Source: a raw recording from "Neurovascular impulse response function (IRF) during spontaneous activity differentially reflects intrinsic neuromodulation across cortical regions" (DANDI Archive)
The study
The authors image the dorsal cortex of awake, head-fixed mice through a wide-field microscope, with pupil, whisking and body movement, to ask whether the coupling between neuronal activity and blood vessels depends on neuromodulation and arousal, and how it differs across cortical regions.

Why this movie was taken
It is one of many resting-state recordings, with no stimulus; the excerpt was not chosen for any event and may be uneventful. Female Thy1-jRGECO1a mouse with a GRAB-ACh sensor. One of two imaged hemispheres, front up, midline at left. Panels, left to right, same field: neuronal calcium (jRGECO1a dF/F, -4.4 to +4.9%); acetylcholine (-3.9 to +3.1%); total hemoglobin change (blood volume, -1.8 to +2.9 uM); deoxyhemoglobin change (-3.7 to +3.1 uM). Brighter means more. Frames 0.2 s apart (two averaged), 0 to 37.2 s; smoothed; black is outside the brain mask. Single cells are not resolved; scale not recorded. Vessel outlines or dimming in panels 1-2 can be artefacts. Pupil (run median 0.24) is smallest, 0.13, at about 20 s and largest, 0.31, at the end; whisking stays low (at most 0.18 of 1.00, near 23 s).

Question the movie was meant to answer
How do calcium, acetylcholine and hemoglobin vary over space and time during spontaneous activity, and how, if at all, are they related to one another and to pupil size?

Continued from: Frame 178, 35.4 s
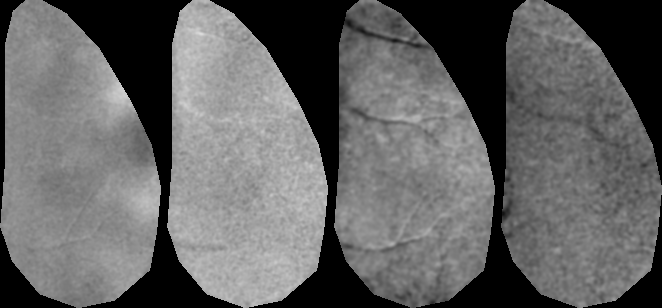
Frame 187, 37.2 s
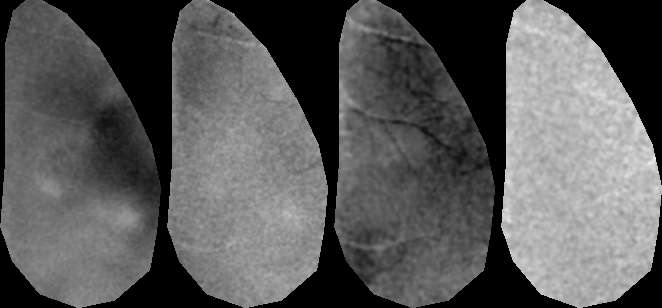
The cortex completes a brief oxygenated inflow, then swings to low blood volume and oxygenation as the pupil reaches its widest. Neurons fire at 35.6-35.8 s in an oblique anterolateral band with foci in central and medial central cortex, one of the largest hemisphere-wide calcium peaks, and decline by 36.2 s. Blood volume is high almost everywhere by 36.0 s, probably too soon and too broad to be mainly a response to this burst; the 34.6-35.0 s firing or a vascular swing fits better.

Anterolateral blood volume falls by 36.4 s while its edge is still active, and deep lateral silence follows by 37.2 s. Re-narrowing therefore did not wait for local neurons to stop. Deoxyhemoglobin is lowest in veins through 36.6 s, then high everywhere by 37.2 s, again trailing volume, though artefact may exaggerate the last step.

Acetylcholine jumps at 35.6 s with midline blood-volume loss, but climbs further at 35.8 s, to its highest level across the hemisphere, as the midline refills. Release before the dilation is therefore plausible, and it immediately precedes the widest pupil reading. It has faded by 36.4-37.2 s, within that reading, so acetylcholine leads or marks the arousal rather than following pupil size.

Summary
Resting cortex fires in short regional bursts, and its blood supply follows many of them on top of larger, hemisphere-wide swings. Lateral sensory and anterolateral (probably orofacial) cortex were the most active, alternating between bursts lasting up to about a second and deep suppression (10.0, 24.0, 37.2 s). A few events recruited most of the hemisphere (1.0, 20.8, 31.4, 35.8 s).

Local blood volume rose 0.6-1.2 s after firing, and deoxyhemoglobin fell about half a second after volume rose. This fits arteriole dilation bringing in more oxygen than neurons used. The best examples were anterolateral at 10.0-12.2 s and lateral at 20.2-23.2 s. Smaller lateral responses to bursts at 9.2, 27.6 and 33.4 s were partly hidden by the swings; anterolateral bursts at 14.0 and 29.6 s had little or none.

Oxygenation rose and fell across the hemisphere every 3-6 s, with deoxyhemoglobin lowest near 2.0, 8.2, 12.6, 18.0, 23.0, 29, 32.2 and 35.6 s, sometimes starting before the burst it might have answered. In other awake mice too, such global fluctuations exceed the local ones (PMC4922613).

Acetylcholine varied broadly, most strongly in medial frontal cortex. Most of its jumps coincided with blood-volume loss in the midline and draining veins, so part may be artefact. But that loss occurred without a jump at 18.0 s, jumps occurred without it at 21.8 and 34.6 s, and the frontal excess usually outlasted it, so some release is credible. Another recording of this mouse shows the same frontal emphasis and two from other mice do not, so sensor expression may contribute.

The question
The movie answers this partly. Calcium is patchy and fast, hemoglobin slower and broader, and acetylcholine the most diffuse. Once the hemisphere mean is removed, calcium led blood volume by 0.8-1.0 s in the areas with a clear relation; the raw relation was weak (r at most about 0.5), because the swings dominate.

Acetylcholine and calcium rose and fell together over the hemisphere (r about 0.7), often in the same 0.2 s step, which shared arousal, crosstalk or artefact could each produce. Slow acetylcholine rises preceded falling deoxyhemoglobin by about 0.4 s (r about -0.7). Release promoting inflow would fit, but so would blood contamination, since sensor contrast in veins mirrored deoxyhemoglobin; in other work blood explains much of such sensors' signal (PMC12119086).

Pupil size did not simply track any signal across the clip (r within about 0.2). Frontal acetylcholine was low at the pupil minimum (near 20 s), rose for about two seconds as it recovered, and pulsed at 34.6-35.8 s just before its maximum, but it was equally low at other times with a mid-sized pupil. One short run cannot show that neuromodulation changes coupling.

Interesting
1. Lateral bursts sometimes moved medially, most clearly at 4.8-5.4, 18.8-19.4 and 20.4-20.8 s. This could be a wave through horizontal connections or sequential thalamic drive. Confidence is moderate: at 21.0 s activity turned backward and at 33.0-33.4 s it moved outward. Optical-flow analysis of many bursts, then silencing the lateral start site, would test it.

2. Anterolateral blood volume fell while neurons there were still active (29.6, 36.4 s), though at 32.4 s it fell only after they went quiet. A hemisphere-wide vascular swing, perhaps vasomotion or systemic pressure, may override local dilation. Confidence is moderate to low because motion may exaggerate these falls. Imaging arteriole diameter with blood pressure and respiration, and comparing bursts by vascular phase, would test it.

3. Deep regional silences occurred beside active cortex (10.0, 24.0, 25.4, 32.8, 37.2 s). These could be local down-states in a quiet or drowsy animal, or inhibition after bursts. Confidence is high that calcium was regionally low, low about the mechanism. Laminar recordings with EEG, and imaging of inhibitory neurons, would separate these explanations.

